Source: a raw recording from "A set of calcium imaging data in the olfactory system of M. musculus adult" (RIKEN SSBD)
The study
In vivo two-photon GCaMP imaging at several levels of the adult mouse olfactory system (sensory neuron cell bodies, their axon terminals in olfactory bulb glomeruli, and mitral/tufted cell dendrites and cell bodies), comparing activity during nasal airflow and during odors at several dilutions.

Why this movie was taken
It is one trial (field posterior1, rate 300, probably mL/min, trial 3) of a series that repeats nasal airflow at different rates (50, 100, 200 and 300 are listed) in the same field. It shows mitral/tufted cell dendrites in glomeruli of the olfactory bulb; the GCaMP variant is not recorded. Both panels show the same 509 x 509 µm field, 1.99 µm per pixel. Left (gray): fluorescence, lightly smoothed. Right: dF/F against the mean of 0-9 s, 4 µm blur; black no change, red +30%, yellow +80%, white +150% or more, blue -25%, cyan -50%. 104 frames, 0.429 s apart, 3-frame running mean, 0.0 to 44.2 s of a 45 s recording. Airflow times are not recorded; onset near 13 s is only inferred from sampled trials, and the end is unknown. There is no motion or bleaching correction. Single sniffs cannot be resolved, and fast flicker or banding may be aliasing.

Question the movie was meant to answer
Does mitral/tufted dendrite fluorescence change during nasal airflow at this rate, and if so where, when and in which direction?

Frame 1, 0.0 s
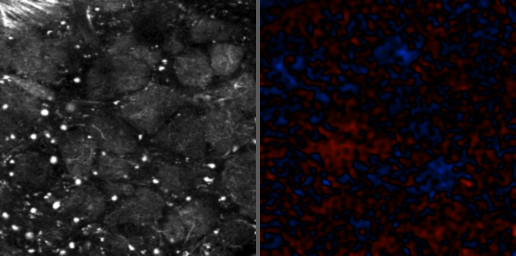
The glomeruli of the olfactory bulb are at rest, with small, unsynchronised differences in calcium between them. Each glomerulus is a ball of neuropil where axons of sensory neurons expressing the same odorant receptor release glutamate onto mitral and tufted cell dendrites. GCaMP in those dendrites reports calcium entry through glutamate receptors and voltage-gated channels, shaped by local inhibition from periglomerular and short-axon cells. The glomeruli appear as dim, rounded patches roughly 60-100 µm wide, packed together with darker seams where juxtaglomerular cells and passing fibres would lie. Thin bright processes inside some are probably dendrite branches; the bright spots between them could be small cell bodies or autofluorescent deposits.

The experiment asks whether airflow without added odor drives this circuit. In other work, many mouse sensory neurons respond to mechanical pressure as well as odorants, so airflow could excite some glomeruli, while lateral inhibition could lower calcium in others.

Airflow has probably not begun. Against the 0-9 s mean, one central glomerular area sits slightly high and a few others slightly low, all weakly. Because these patches are glomerulus-sized, they probably reflect spontaneous or breathing-related input beyond the fine-grained noise, though slight tissue drift could contribute.

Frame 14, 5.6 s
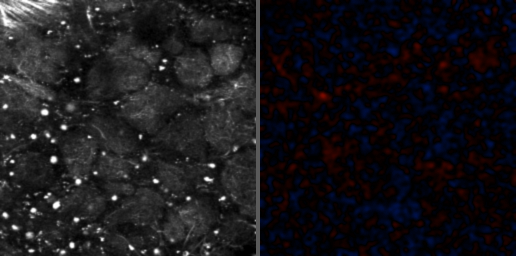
The mitral and tufted dendrites remain at baseline, but individual glomeruli drift up and down on their own schedules. A glomerulus near the lower middle rises weakly by 0.9 s and is back near its mean by 2.6 s. One left of centre sits low at 1.7-2.6 s and slightly high at 4.7 s, while one near the bright fibre bundle rises along its rim at 3.9-4.7 s. By 5.6 s nearly all have settled, with no lasting or field-wide change.

The changes stop at glomerular borders, as expected where sister dendrites share one receptor-specific input and, in other work, are also coupled by gap junctions. Their different timing and direction argue against tissue drift as the only cause. Ongoing receptor-neuron input, breathing and local inhibition probably all contribute, although aliased breathing could mimic these slow swings and the running mean stretches them. An airflow response will need to exceed these swings or outlast them.

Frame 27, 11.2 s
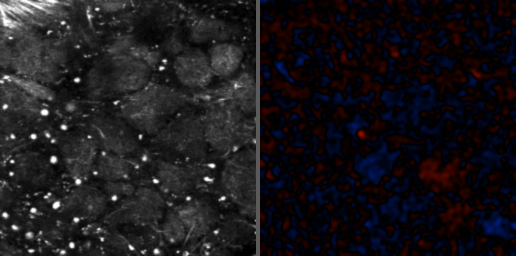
The mitral and tufted dendrites still show only spontaneous, glomerulus-by-glomerulus swings, now including a brief dip shared by a few glomeruli. The left-of-centre glomerulus, slightly high at 5.6 s, is clearly low at 8.6-9.4 s, by about 8%, and back near its mean by 10.3 s. A lower-middle glomerulus stays a few percent low for most of 5.6-9.4 s. The shared dip could reflect a pause in breathing-driven receptor input or wider inhibition through short-axon cells. A focus shift is less likely, because the bright static spots keep their brightness and the tissue stays aligned.

By 11.2 s the activity has diverged: one glomerulus right of centre, faintly raised at 10.3 s, is distinctly higher, at about +7%, while a smaller one to its left and another near the lower corner are low. Lateral inhibition could produce this opposition, but independent inputs would too. The rise precedes the inferred airflow onset, so it is probably spontaneous unless airflow began earlier.

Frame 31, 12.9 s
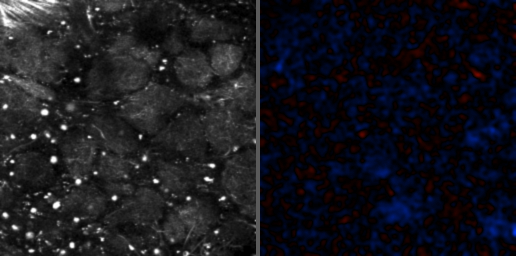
The dendrites are losing their one clear spontaneous rise, and the balance across the glomeruli now tips slightly toward lower calcium. The raised glomerulus right of centre holds through 11.6 s, weakens at 12.0-12.4 s and is back near its mean by 12.9 s, so its excitation lasted only about 2 s. Receptor-neuron input probably waned there while calcium was pumped out, with GCaMP decay and the running mean slowing the apparent fall.

The low glomerulus to its left stays low, near -5%, as its neighbour falls, so the two do not swap signs as a simple mutually inhibiting pair might. The dip in the lower-middle glomerulus deepens to about -7% by 12.4 s, dips appear in a small upper-right glomerulus and one near the right edge, and the lower-corner one stays low. Reduced input or lateral inhibition could cause this. The left fibre bundle brightens by about 8% and fades again with no measurable movement of the tissue, so this too is probably activity. No airflow excitation is evident yet.

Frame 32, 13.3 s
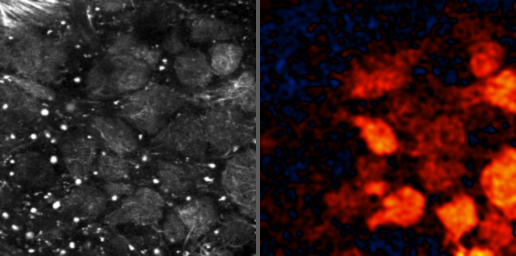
Mitral and tufted dendrites in a subset of glomeruli now take up calcium abruptly and nearly together, far exceeding the earlier spontaneous swings. The strongest rises, roughly +35-50%, fill glomeruli at the right edge, in the lower middle and lower right, and an elongated one near the centre. Several others rise weakly, while the upper-left region stays flat or slightly low.

The timing fits the inferred airflow onset near 13 s. Receptor neurons probably fired together, releasing glutamate that depolarised the dendrites and opened calcium channels. The pattern probably reflects receptor-specific sensitivity to pressure, though trace odorants carried by the air could also contribute. Glomerular borders stay in place and sharply bound the signal, arguing against a focus shift.

The lower-middle glomerulus that was low at 12.9 s is now among the strongest, so its dip did not prevent excitation. The patch low near the right edge stays near baseline, perhaps through weak input or local inhibition. The running mean blurs exact onset and order.

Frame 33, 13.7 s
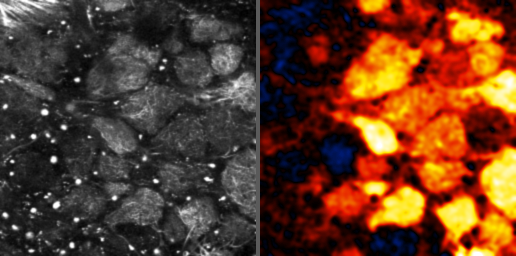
The excitation both strengthens and spreads, so mitral and tufted dendrites in most glomeruli of the central and right-hand field are now loading calcium. The first responders more than double, with the elongated central glomerulus and those at the right edge reaching about +110-125%. The large upper-middle glomerulus climbs from about +20% to +70%, and an upper-right one goes from barely raised to about +80%. Receptor-neuron firing is probably continuing, with weaker or later inputs joining. Line-by-line scanning could exaggerate the lag of the upper glomeruli, and the running mean stretches every rise.

The response remains selective. The upper-left region stays flat or slightly low, apart from a small patch on its inner side that rises to about +20%, and a patch near the right edge hardly rises. A glomerulus just left of the elongated one falls by about 9%, and an area at the lower edge by about 5%. Lateral inhibition recruited by active neighbours or a loss of ongoing receptor input would fit, but these dips are no deeper than earlier spontaneous ones and must persist to count as suppression.

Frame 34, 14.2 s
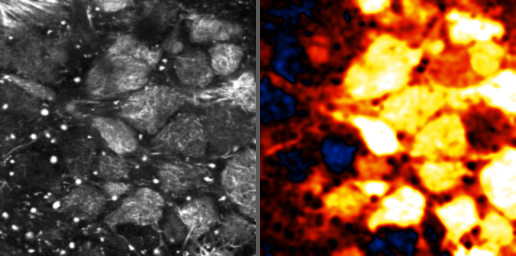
The mitral and tufted dendrites are still gaining calcium, and the later-rising glomeruli are catching up with the first responders. The glomerulus below the large upper-middle one and its right-hand neighbour roughly double, from about +50% to +90-105%, while the upper-middle one passes +100%. The elongated central glomerulus and those at the right edge now reach the top of the scale, so any further rise there is hidden. Sustained receptor-neuron glutamate release, with calcium entering faster than it is cleared, would explain this.

Thin processes between glomeruli also rise, probably dendrite shafts carrying the depolarisation beyond the tufts. Several bright spots stay near baseline beside active neuropil, favouring autofluorescent deposits or unresponsive cells.

Selectivity persists: the patch near the right edge rises only to about +12%, and the low glomerulus beside the elongated one is near -11%, now slightly below its earlier spontaneous dips. That is compatible with lateral inhibition, but the running mean makes these two frames overlap, and lost input remains possible.

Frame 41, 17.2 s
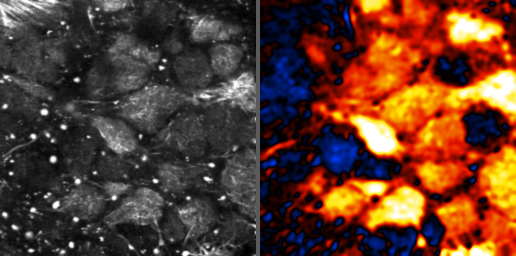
The mitral and tufted dendrites pass their peak and begin clearing calcium, each glomerulus at its own rate. The upper-middle glomerulus peaks near 14.6 s and falls to about +45% by 17.2 s, while its neighbour below peaks near 15 s and ends near +60%. Those at the right edge and lower right also fall, but the elongated central glomerulus stays near the top of the scale, where a decline could be hidden. Receptor-neuron adaptation or inhibition of their terminals could weaken the input unevenly. Below the lower-middle glomerulus, a round body about 10 µm wide at the end of a shaft leaving that glomerulus lights up to about +130% at 15.4 s, after the tuft itself peaked. It is probably a tufted cell body firing on its glomerular input.

Weakly excited glomeruli reverse: one at upper right and one below the elongated glomerulus drop from about +40-50% to at or below baseline, and the left fibre bundle swings from about +25% to -10%. The low glomerulus beside the elongated one deepens to about -17% and has stayed low for over 3 s, outlasting earlier dips. This strengthens the case for suppression, through lateral inhibition or loss of tonic receptor input. In odor experiments, falls in mitral/tufted calcium were nearly always matched by falls in glutamate onto the same glomerulus (PMC8059884). The tissue begins to shift by about 1 µm, too little to explain these glomerulus-bound changes.

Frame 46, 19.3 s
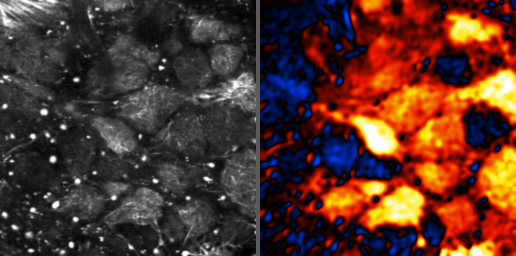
The mitral and tufted dendrites settle into an uneven plateau, with strong calcium signals retained in some glomeruli, waning in others, and small swings on top. The upper-middle glomerulus declines to about +40% and its upper part to about +20%. The neighbour below it instead rebounds from about +60% to +78% at 18.4 s and falls to about +50% by 19.3 s. The right-edge and lower-middle glomeruli dip near 18 s and recover by 19.3 s, and the lower-right one falls from about +55% to +30% and partly recovers. The elongated central glomerulus now falls just below the top of the scale in places, exposing a small decline. Rises in the middle of the decline mean calcium is still entering, which fits continuing receptor-neuron input that adapts unevenly better than an end of airflow.

Low calcium is just as persistent. The glomerulus beside the elongated one stays near -17 to -20%, now for over 5 s, and the upper-right one that had lost its early excitation slips to about -6%. Excitation giving way to inhibition, through periglomerular or short-axon cells, could explain that reversal, but fading input could too. Stable glomerular borders make a focus shift less likely.

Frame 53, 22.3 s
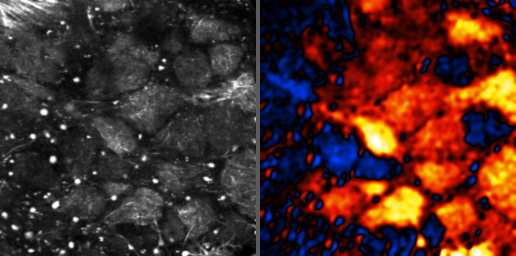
The mitral and tufted dendrites keep losing calcium slowly, but rebounds in several glomeruli show they are still being driven. The elongated central glomerulus now drops clearly below the top of the scale over much of its area, to about +120%, so its decline is no longer hidden. The upper-middle glomerulus fades from about +35% toward +20%, probably through receptor-neuron adaptation and presynaptic inhibition of their terminals.

The neighbour below the upper-middle one dips to about +40% at 19.7 s, recovers to about +63% at 21.0 s and is back near +37% by 22.3 s. The lower-right, lower-middle and right-edge glomeruli rise later, the lower-right one from about +25% to +47% by 22.3 s. Passive clearance, slow GCaMP decay or bleaching alone would not produce these staggered rises. Renewed receptor-neuron input would. The swings come about 3 s apart; breathing could pace them, directly or by aliasing, but other trials at this rate show swings at nearly the same times, which favours an origin locked to the airflow.

The glomerulus beside the elongated one remains near -17%, now for over 8 s, even as its excited neighbour weakens. Any lateral inhibition there is therefore not simply proportional to that neighbour's calcium; wider inhibition or lost input remains possible.

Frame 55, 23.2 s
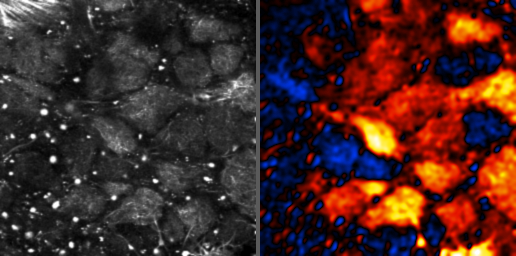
The mitral and tufted dendrites lose calcium together in many glomeruli, so the late rebounds were brief. The lower-right glomerulus gives up its recent gain, falling from about +47% to +30%. The one below the upper-middle glomerulus and its neighbour right of the elongated one slip to roughly +20-25%, the strong lower-middle glomerulus falls from about +90% to +73%, and the elongated central one slips to about +105%. The small glomerulus below the elongated one and the one above the lower-right glomerulus hold nearly steady, and the upper-middle one stays near +20%. A shared dip in receptor-neuron input, on top of slow adaptation, would explain this. The tissue stays aligned, so a focus change is less likely.

A small round glomerulus at upper right, slightly raised at 22.3 s, turns weakly low beside the already low one. Spreading inhibition or reduced input could cause that, though the change is still within the size of earlier spontaneous swings. The glomerulus beside the elongated one remains near -17%, now for over 9 s.

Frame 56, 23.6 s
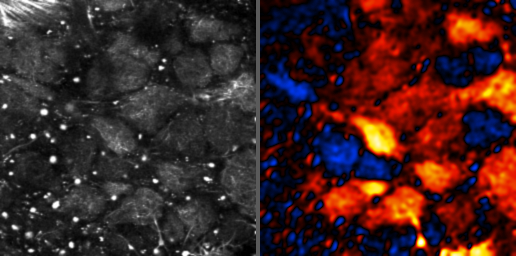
The mitral and tufted dendrites now lose calcium faster in one cluster of glomeruli, and this is the sharpest drop since the early post-peak fall. The lower-middle glomerulus falls from about +73% to +50%, the lower-right one from about +30% to +15%, and the large right-edge one slips to +40%. The elongated central glomerulus declines only slightly, and the small one below it and the one above the lower-right glomerulus barely change, so field-wide bleaching or a uniform focus shift is unlikely.

Receptor-neuron glutamate release has probably dropped in the declining glomeruli, letting clearance outpace calcium entry. Airflow may be ending about 10 s after onset, with the other glomeruli lagging, but another brief trough in the input would look the same so far.

The tufted cell below the lower-middle glomerulus does the opposite. Its round cell body brightens from about +100% to +130%, and the dendrite joining it to the glomerulus holds its signal while the tuft dims. Calcium is therefore entering this cell anew, perhaps as inhibition lifts or through an offset response. The strongly suppressed glomeruli stay low, though a weakly low area on the left edges just above baseline.

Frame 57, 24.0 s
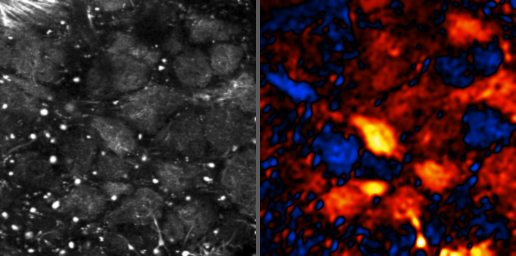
The drop in calcium deepens and spreads to more glomeruli, making an end or sharp weakening of the airflow drive more likely. The lower-middle glomerulus falls from about +50% to +33%, the large right-edge one from about +40% to +22%, and the lower-right one reaches baseline. The upper-right excited glomerulus and the one beside the right-hand fibre bundle now join, losing roughly a quarter to 40% of their signal. Receptor-neuron glutamate release has probably fallen across these inputs, letting calcium clearance dominate; the running mean smooths the fall.

The elongated central glomerulus and the small one below it still barely change, so their input or calcium clearance must differ. The tufted cell body below the lower-middle glomerulus climbs further, to about +140%, and its dendrite brightens with it, so this cell is excited while most of its glomerulus loses calcium.

The strongly suppressed glomerulus beside the elongated one remains low, but the one just below the elongated glomerulus moves back toward baseline, and glomeruli on the left that airflow had not excited begin to rise, to about +4-9%. Inhibition or loss of input may be easing there, or an offset response beginning.

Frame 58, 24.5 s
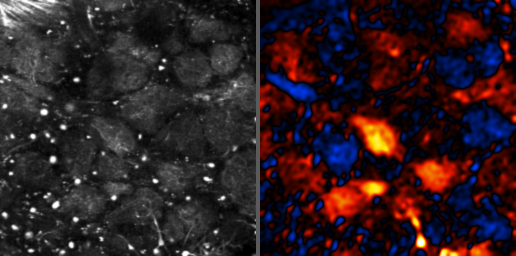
The calcium signal keeps draining from the excited mitral and tufted dendrites, and some glomeruli now reach or slightly pass their resting level. The large right-edge glomerulus falls from about +22% to +8%, the upper-right one and the one beside the right-hand fibre bundle lose about half of their signal, and the area right of the elongated glomerulus reaches baseline. This third successive decline strengthens the case for airflow ending or weakening over a single breathing trough.

The lower-right glomerulus, once strongly excited, is only about 3% below baseline, within its earlier swings. The lower-corner one beside it is lower, near -7%, but it was about that low just before airflow, so neither is clear post-excitatory inhibition.

The elongated central glomerulus now begins to fall, from about +90% to +72%, while the small one below it and the one above the lower-right glomerulus largely hold, probably through persistent input or slower clearance. The low patch just below the elongated one reaches baseline, and glomeruli on the left rise further, to about +10-15%, while the glomerulus beside the elongated one stays near -16%. The tufted cell body below the lower-middle glomerulus remains at its peak, near +145%.

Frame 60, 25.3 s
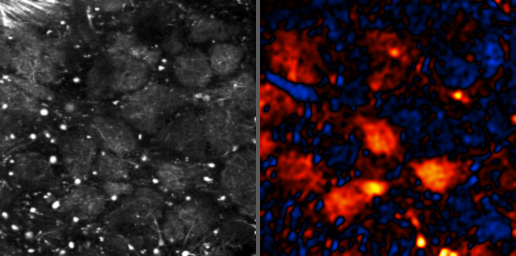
The mitral and tufted dendrites now show excitation draining and suppression relaxing together, which strongly supports airflow having ended or weakened. The elongated central glomerulus drops sharply, from about +72% to +39% in under a second. The upper-right excited glomerulus and most of the neuropil beside the right-hand fibre bundle return near baseline. Receptor-neuron glutamate release has probably fallen there too, leaving calcium clearance and GCaMP decay to dominate.

The suppressed glomerulus beside the elongated one, low since about 13.7 s, rises from about -16% to -5%, and the right-hand patch recovers too. Release from lateral inhibition or the return of tonic receptor input would explain this. Opposite, glomerulus-bound changes argue against bleaching or uniform defocus.

The small glomerulus below the elongated one and the one above the lower-right glomerulus remain high, near +70% and +45%. Glomeruli on the left that were flat or slightly low during airflow brighten to about +15-20%. Individual cells also switch: the tufted cell body below the lower-middle glomerulus starts to fall, while a small round body beside the right-hand bundle doubles to about +80%. Disinhibition or an offset response could drive these late rises; in other work, some juxtaglomerular neurons respond to the end of an odor (PMC3578271).

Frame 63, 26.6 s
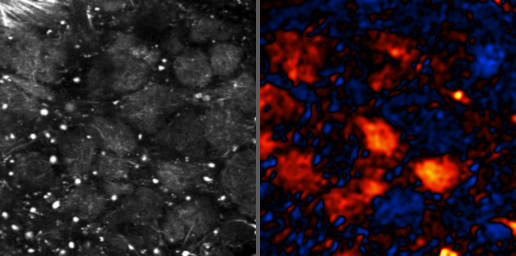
The mitral and tufted dendrites keep relaxing after the airflow drive faded, and the strongly excited lower-middle glomerulus slips slightly below its early mean. It reaches about -8%, close to the -7% it showed just before the response, so it has returned to its recent resting level more than it has been suppressed. The small glomerulus below the elongated one finally falls from about +70% to +40%, and its left neighbour dims too. The elongated glomerulus pauses near +40% and the one above the lower-right glomerulus holds near +45%, so their input or clearance remains slow.

Suppression lifts unevenly: the glomerulus beside the elongated one and the larger upper-right one reach baseline, while the small upper-right one falls further, to about -14%.

Single cells and fibres fire in turn while the tissue stays aligned. The tufted cell body and dendrite below the lower-middle glomerulus lose their signal, from about +100% to +20%. The round body beside the right-hand bundle reaches almost +100%, and a fibre near the lower-right corner rises to about +40%. Offset responses or release from inhibition would explain such staggered activity better than movement.

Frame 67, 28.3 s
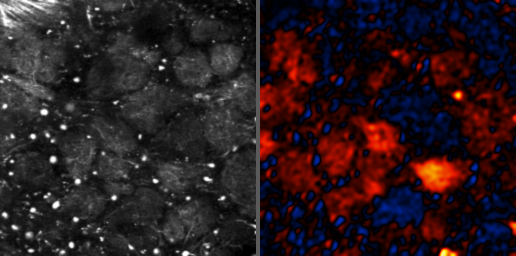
Some mitral and tufted dendrites suppressed during the airflow response now overshoot their resting calcium, while excited ones keep relaxing. The glomerulus beside the elongated one, near baseline at 26.6 s, begins rising at 27.0 s and reaches about +19% by 28.3 s, with its largest step at the end. The larger upper-right glomerulus and the right-hand patch climb more gradually to about +8-9%, the left fibre bundle turns from low to about +12%, and the small upper-right glomerulus recovers from about -14% to near baseline. Rebound firing as inhibition lifts would explain this, although an offset response or returning breathing-driven input could too. Only the first of these clearly exceeds the earlier spontaneous swings, and it needs to persist.

The elongated glomerulus falls from about +41% to +27%, the small one below it fades similarly, and the upper-middle one changes little. The glomerulus above the lower-right one dips and returns to about +45%, probably through persistent input. The lower-middle glomerulus stays near -7 to -9%, its level just before airflow. Opposite changes in adjacent glomeruli argue against a uniform focus shift.

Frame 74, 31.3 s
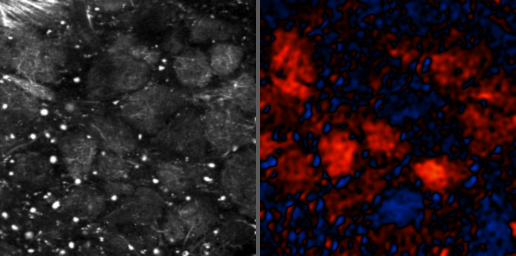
Calcium in the mitral and tufted dendrites is now higher in several glomeruli that were suppressed or unresponsive during airflow, while the remaining airflow excitation drains away. The glomerulus beside the elongated one fluctuates slightly but ends stronger, near +27%. It has stayed raised for about 4 s, outlasting the clearest earlier spontaneous rise, so its overshoot now looks like a real after-response. The larger upper-right glomerulus reaches about +16% by 30.5 s, the right-hand patch about +12% near 30 s, and the left fibre bundle about +30% at 30.9 s, while the small upper-right glomerulus rises weakly and fades.

The upper-left glomerulus, raised since about 25 s, holds near +13-17%. It fell only slightly during airflow, so rebound from strong suppression cannot easily explain every late rise; a receptor-neuron offset response or returning breathing-driven input is also plausible.

The glomerulus above the lower-right one falls from about +46% to +28%, and the small one below the elongated glomerulus nears baseline, as expected if slow input or clearance is running out. The lower-middle glomerulus remains near -9%, little different from just before airflow.

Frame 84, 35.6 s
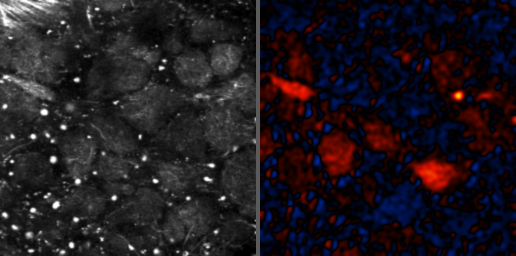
The mitral and tufted dendrites are returning toward resting calcium as most late after-responses fade. The upper-left glomerulus falls fastest, mostly by 32.2-32.6 s, from about +17% to +8%. The glomerulus beside the elongated one holds near +28% until 32.6 s, dips, partly recovers at 34.3 s and ends near +16%, and the larger upper-right one drops to about +5%. Rebound or offset drive is probably waning, with small fluctuations in input on top. The lower-middle glomerulus eases only slightly, to about -6%.

The glomerulus above the lower-right one is the exception: it dips to about +20% at 32.2 s, climbs back to +30% by 34.3 s and ends near +24%. Clearance alone would not make it rise again, so some renewed input is likely.

The left fibre bundle brightens from about +15% to +29% by 34.3-34.7 s and stays up. The round body beside the right-hand bundle, back at baseline by 32 s, rises again to about +70% at 35 s. The tissue stays aligned, so these are probably new bouts of calcium entry in the bundle's processes and in a single cell.

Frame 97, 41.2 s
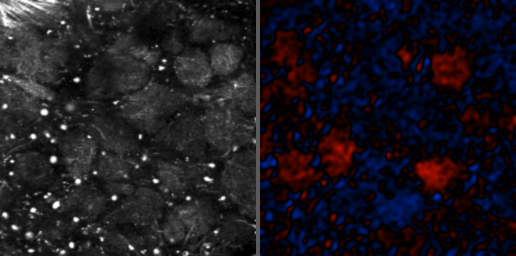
The mitral and tufted dendrites have lost nearly all the airflow excitation, and independent slow swings in individual glomeruli now dominate. The elongated central glomerulus, near +12% at 35.6 s, flickers faintly and reaches baseline by 38.6 s. The glomerulus beside it stays raised at about +16-20%, dips to +10% at 40.3 s and partly recovers, so its after-response is fading unevenly. The one above the lower-right glomerulus peaks again near +30% at 36.5 s, then slips to about +14%, fitting renewed but weakening input.

The upper-left glomerulus rises slightly until 37.3 s and fades, the larger upper-right one climbs back to about +9%, and a lower-left one strengthens to about +12% at 39.5-40.3 s. Such staggered changes resemble the pre-airflow activity and probably reflect returning receptor-neuron input and local inhibition. The lower-middle glomerulus stays near -7%, its pre-airflow level.

The round body beside the right-hand bundle returns to baseline by 38 s and the left bundle fades to about +6% by 41.2 s, each on its own schedule, as expected of separate bouts of activity ending.

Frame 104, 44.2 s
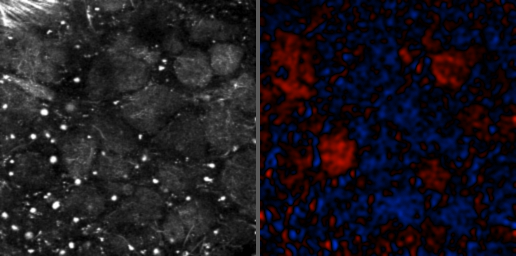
The mitral and tufted dendrites end the trial with their airflow excitation gone, but calcium in individual glomeruli has not fully reset. The glomerulus above the lower-right one falls from about +18% at 42 s to +6% by 44.2 s, so its renewed input is probably running out. The one beside the elongated glomerulus, near +12% at 42 s, recovers to about +22% by 43.3 s and eases to +16%, the upper-left one strengthens to about +10% as the lower-left one fades, and the larger upper-right one dips and recovers. Such separate timing argues against focus drift alone and fits receptor-neuron input and local inhibition acting glomerulus by glomerulus.

The lower-middle glomerulus stays near -8%, about where it was just before airflow. Much of the central neuropil is also 3-5% low, so slight bleaching or loss of tonic input could account for it.

In this trial, then, the inferred airflow period brought selective excitation in many glomeruli, probable suppression in a few, and slow after-responses, mainly upward, in glomeruli that airflow had suppressed or left nearly flat.

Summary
Receptor neurons release glutamate onto mitral and tufted cell dendrites within glomeruli, where local interneurons shape the response. GCaMP reports the resulting calcium. Until 12.9 s, individual glomeruli showed only small, staggered swings of up to about 12%. At 13.3 s many gained calcium nearly together, and by 14.2 s the strongest reached the +150% top of the scale, while one beside the elongated central glomerulus fell, settling near -17%. Receptor neurons probably drove the excitation, through pressure sensitivity or trace odorants; lateral inhibition or loss of tonic input could explain the lows.

Responses then diverged: the upper-middle glomerulus faded from about 14.6 s, whereas the elongated one stayed strong until about 24 s. Swings about 3 s apart rode on the plateau. From 23.6 to 26.6 s most excitation drained and suppression lifted, probably because airflow ended or weakened. Some suppressed or nearly flat glomeruli then rose by about 10-30%, and single cells and fibres fired in turn. By 44.2 s excitation had gone, but slow after-responses remained.

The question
The movie answers this partly. Dendrite fluorescence clearly changes, in both directions and by glomerulus. It rises in most central and right-hand glomeruli at 13.3-14.2 s (the 13.7 s frame shows this best), stays raised in many at 23.2 s and has mostly fallen by 26.6 s. It drops in a few, most convincingly beside the elongated glomerulus, from 13.7 to about 24.5 s. The upper-left region barely responds until the drive ends.

Excitation far exceeds baseline swings, and sharp glomerular borders and a shift of only about 1 µm argue against movement. Suppression is smaller, but two other trials at this rate show the same low, offset rise and timing. Single trials at 50 and 100 kept the initial peak but lost most of the plateau in many glomeruli and showed a weaker low, which suggests rate dependence. Attribution to airflow still rests on inferred timing, and top-of-scale values hide the largest peaks.

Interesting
1. The glomerulus beside the elongated one goes from about -17% to +28% after the drive fades and is still near +16% at 44.2 s. This could be rebound from inhibition, a receptor-neuron offset response or a swing in tonic input. The reversal is sure, because it repeats across trials; the mechanism is not. In odor experiments, mitral/tufted suppression was nearly always matched by less glutamate, with little evidence for lateral inhibition (PMC8059884). Imaging glutamate or receptor terminals alongside the dendrites, or blocking GABA receptors locally, would separate these.

2. Glomeruli decay at different rates: the upper-middle one fades within seconds, while the one above the lower-right glomerulus outlasts most and partly recovers late. Receptor-specific adaptation or presynaptic inhibition could explain this. I am confident of the difference, less of the cause. Repeated trials with recorded airflow and breathing, plus terminal imaging, would test it.

3. Single cells do not simply follow the tuft. A probable tufted cell below the lower-middle glomerulus rises again to about +145% at 24.5 s while that glomerulus loses its calcium, and a round body beside the right-hand bundle follows at about 26 s. Both recur at nearly the same time in two other trials at this rate, so movement is unlikely. Release from inhibition or offset drive could cause it. The events are sure, the cell identity probable. Cell-type labels and faster imaging of bodies and tufts together would test it.

